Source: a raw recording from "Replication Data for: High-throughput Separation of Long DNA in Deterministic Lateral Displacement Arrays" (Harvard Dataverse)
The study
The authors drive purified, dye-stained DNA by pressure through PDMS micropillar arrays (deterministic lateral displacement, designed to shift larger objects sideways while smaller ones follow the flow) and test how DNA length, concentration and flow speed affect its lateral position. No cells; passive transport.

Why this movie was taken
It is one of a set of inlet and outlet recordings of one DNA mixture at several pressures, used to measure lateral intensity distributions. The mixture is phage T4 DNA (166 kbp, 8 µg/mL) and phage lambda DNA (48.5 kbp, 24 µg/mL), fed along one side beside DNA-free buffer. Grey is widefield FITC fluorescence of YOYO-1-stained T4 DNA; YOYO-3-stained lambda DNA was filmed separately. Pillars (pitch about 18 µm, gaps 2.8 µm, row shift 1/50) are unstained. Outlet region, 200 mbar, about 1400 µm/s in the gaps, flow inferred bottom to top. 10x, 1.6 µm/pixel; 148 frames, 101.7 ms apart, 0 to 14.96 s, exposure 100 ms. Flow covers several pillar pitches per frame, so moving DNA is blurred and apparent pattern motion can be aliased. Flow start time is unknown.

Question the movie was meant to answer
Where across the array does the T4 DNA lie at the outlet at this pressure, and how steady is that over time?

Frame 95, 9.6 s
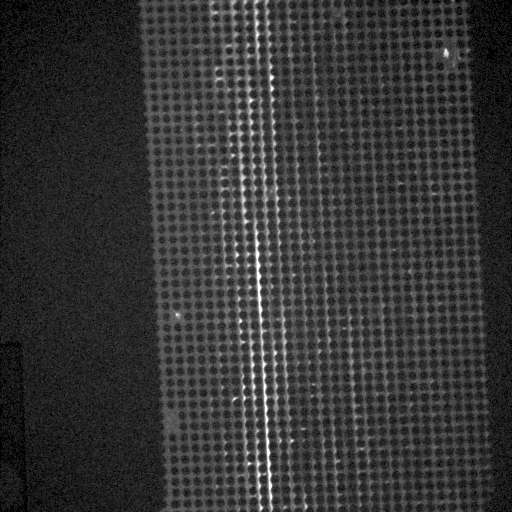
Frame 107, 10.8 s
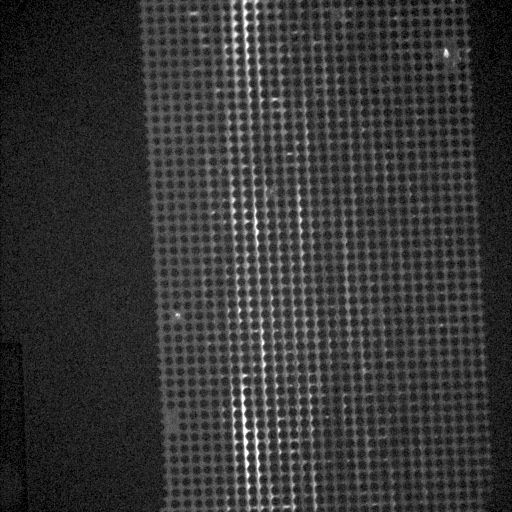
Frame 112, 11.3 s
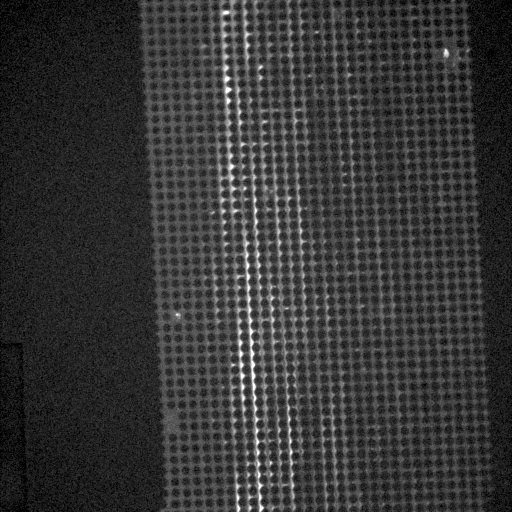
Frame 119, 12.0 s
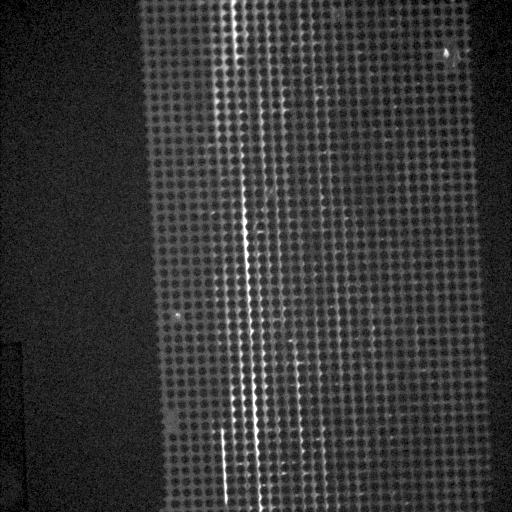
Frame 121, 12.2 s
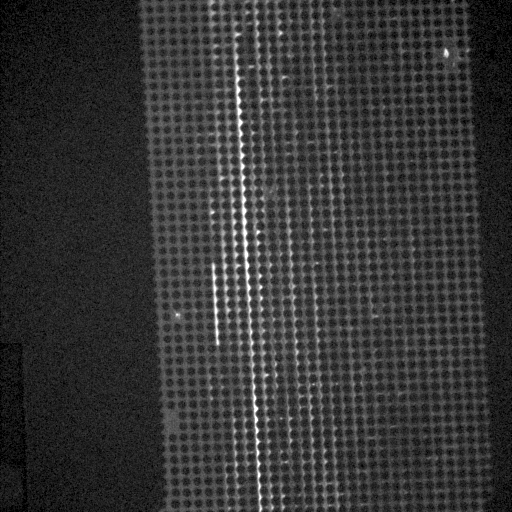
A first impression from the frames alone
Millimetre-scale T4 trains confined to one lane, with much weaker neighbours. Seen: one lane stays far brighter than both neighbours over most of the field for several frames. The run is longer than the field and ends in fronts that move downstream. Established: an extended T4 molecule (roughly 60-70 µm) plus about 130-140 µm of exposure travel cannot make such a streak. Inference: many molecules follow one another. A smooth uneven feed would be expected to spread over several lanes after a long array, so confinement to one lane suggests clustering, entanglement or capture by a preferred lane upstream. An intermittent point source upstream, such as DNA shed from a clog, is the main alternative.

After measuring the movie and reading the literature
DNA sorting lanes carry separate millimetre-long bright trains
In one movie near the outlet of a DNA-sorting pillar array, long DNA passes in uneven trains that stay in their own gap between pillar columns, with neighbouring lanes only weakly linked; unevenness made upstream and carried along by a device that keeps DNA in its lane would explain this, but the upstream cause was not tested.

What could not be tested comes first. No inlet, dilute or lambda-free recording was available, so what makes the DNA uneven remains an inference.

Long DNA pushed through a tilted pillar array is meant to follow the pillar columns while smaller molecules follow the flow. The question was why one gap column sometimes carries a bright T4 train longer than the field while its neighbours stay dim.

Of the two trains pointed to, one is clear. Lane 8 in frames 116-128 is about 2.3 times brighter than both neighbours and for twelve frames dominates at least half the field, about 1.3 mm of DNA at 1.1 mm/s. The lane 9 example is only 1.5 times its left neighbour. Drift, repeated frames, saturation, noise and light leaking between lanes do not explain them, and exposure smear, about 0.1 mm, is too short.

The first reader expected an uneven feed to spread over several lanes. DNA in displacement mode does not do that. The lattice is sheared close to the designed 1/50 and the streaks follow the columns. In 10 of 10 core lanes, brightness entering at the bottom is best matched by the same lane at the top, 0.7 mm on. Confinement within the field therefore needs no capture or entanglement. Retention along the whole 23 mm was not measured.

Core lanes vary by 40-58% with a correlation length near half a millimetre. They are weakly coupled, not independent: neighbours correlate at 0.13, more than chance (p about 0.01), and one pair reaches 0.49. Their sum still varies about as independence predicts, which argues against strong pulsing or one stream hopping between lanes. Six trains of five or more frames occur, against a median of nine in shifted lanes, and no run-length test was significant. The highlighted trains are thus the tail of ordinary lane fluctuations, picked because they are bright. Throughput arithmetic suggests far smaller fluctuations from counting alone, so T4 probably arrives grouped or unevenly fed.

One of four other movies, T4 at 3000 mbar, shows brief single-lane dominance; three lambda movies show almost none, although lambda keeps its lane in 15 of 16 and 16 of 18 lanes. Lambda molecules are about ten times more numerous, so this does not show a T4-specific mechanism.

The source paper, the nearest known work, reports density variation along the T4 stream with a 0.5 mm scale and suggests entanglement and viscoelasticity. A later paper attributes stripes in DNA flows to uneven sample and inlet focusing. What is left as new is the lane-by-lane view, in one movie, below T4's own overlap concentration: a modest new case of a known effect.

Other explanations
1. Clusters or entangled T4 moving as groups. For: fluctuation above estimated counting noise; isolated objects holding one lane (lane 5, frames 119-124, integral 6,550-6,940), order 100 or more T4 if my calibration holds; DNA samples not filtered. Against: those objects are about 130 um long, the exposure smear, unlike mm trains, and could be debris. Not tested further. About 0.3, overlaps with the best explanation.

2. Shedding from a clog upstream. For: single lane, sharp ends. Against: all 10 core lanes fluctuate, so one source per lane would be needed. About 0.1.

3. A preferred capturing lane. Against: the 6 trains lie in lanes 7, 8 (two), 9, 10 and 13. About 0.03.

4. Device-scale wave or pressure pulsing. For: weak positive neighbour correlation (p about 0.01). Against: summed CV is within the independent range (p 0.24). Not the main cause, but a small shared part is not excluded. About 0.1.

5. One stream hopping between lanes. Against: it needs negative neighbour correlation; the most negative pair is -0.09. About 0.03.

6. Chance alignment of ordinary lane fluctuations makes the highlighted trains look special. For: every run test (p 0.29-0.99). Accepted, compatible with the best explanation.

7. Drift, saturation, display, noise, crosstalk: excluded as the main cause.

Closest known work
Nearest: PMC9611613 (opened). Same device, T4 and mixture; reports density variation along the stream with a 0.5 mm scale and proposes entangled groups. Differs: 23 ug/mL, up to 17 mm/s, whole stream rather than single lanes.

PMC10893274 (opened in passages): lambda DNA at 400 ug/mL in square, hexagonal, disordered and sparse arrays. A caption attributes vertical stripes at lower flow "most likely" to sample concentration fluctuations with viscoelastic focusing in the inlet channels; also reports flow-direction coupling without lateral coupling in a sparse array. Differs: higher concentration, no DLD tilt, stripes not followed lane by lane.

PMC10603618 (opened in passages): DNA waves in arrays of triangular pillars; says waves affected separation in DLD devices. Differs: lateral, device-scale waves.

"Lane change in flows through pillared microchannels" (De 2017) was seen only as a reference and not opened.

Left as new: lane-by-lane measurement of weak coupling and retention, and unevenness below T4's own overlap concentration.

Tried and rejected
Rejected as main cause: whole-stream pulsing, lane hopping, a fixed preferred lane. Tested and not found: trains longer or more numerous than in circularly shifted lanes. Corrected: my first claim of full lane independence compared a mean correlation with the spread of single pairs; the proper joint null shows weak coupling (p about 0.01).

Measurements against my reading: weak neighbour coupling; lane 10 to 11 match of 0.42 against 0.50 for lane 10 itself; 1 of 16 and 2 of 18 lambda lanes not matching themselves best; lane 9 event weak; fewer trains (6) than the null median (9).

Processing: the 100 ms exposure smears about 110 um, and lane signals were averaged over 5 px across and one pitch along. Baseline removal (2nd percentile) changes contrast, and at other baselines the longest run was 9-17 frames at 1.3-1.5x. Smearing cannot make 1.3 mm trains, but baseline choice affects the brightness ratios. The 15 s excerpt and the choice of frames 93-131 favour the brightest trains. Peak ratios at T4 3000 mbar (up to 23.7) were not used because their neighbours are near zero after subtraction. Six searches found no report of single-lane trains in a DLD array.

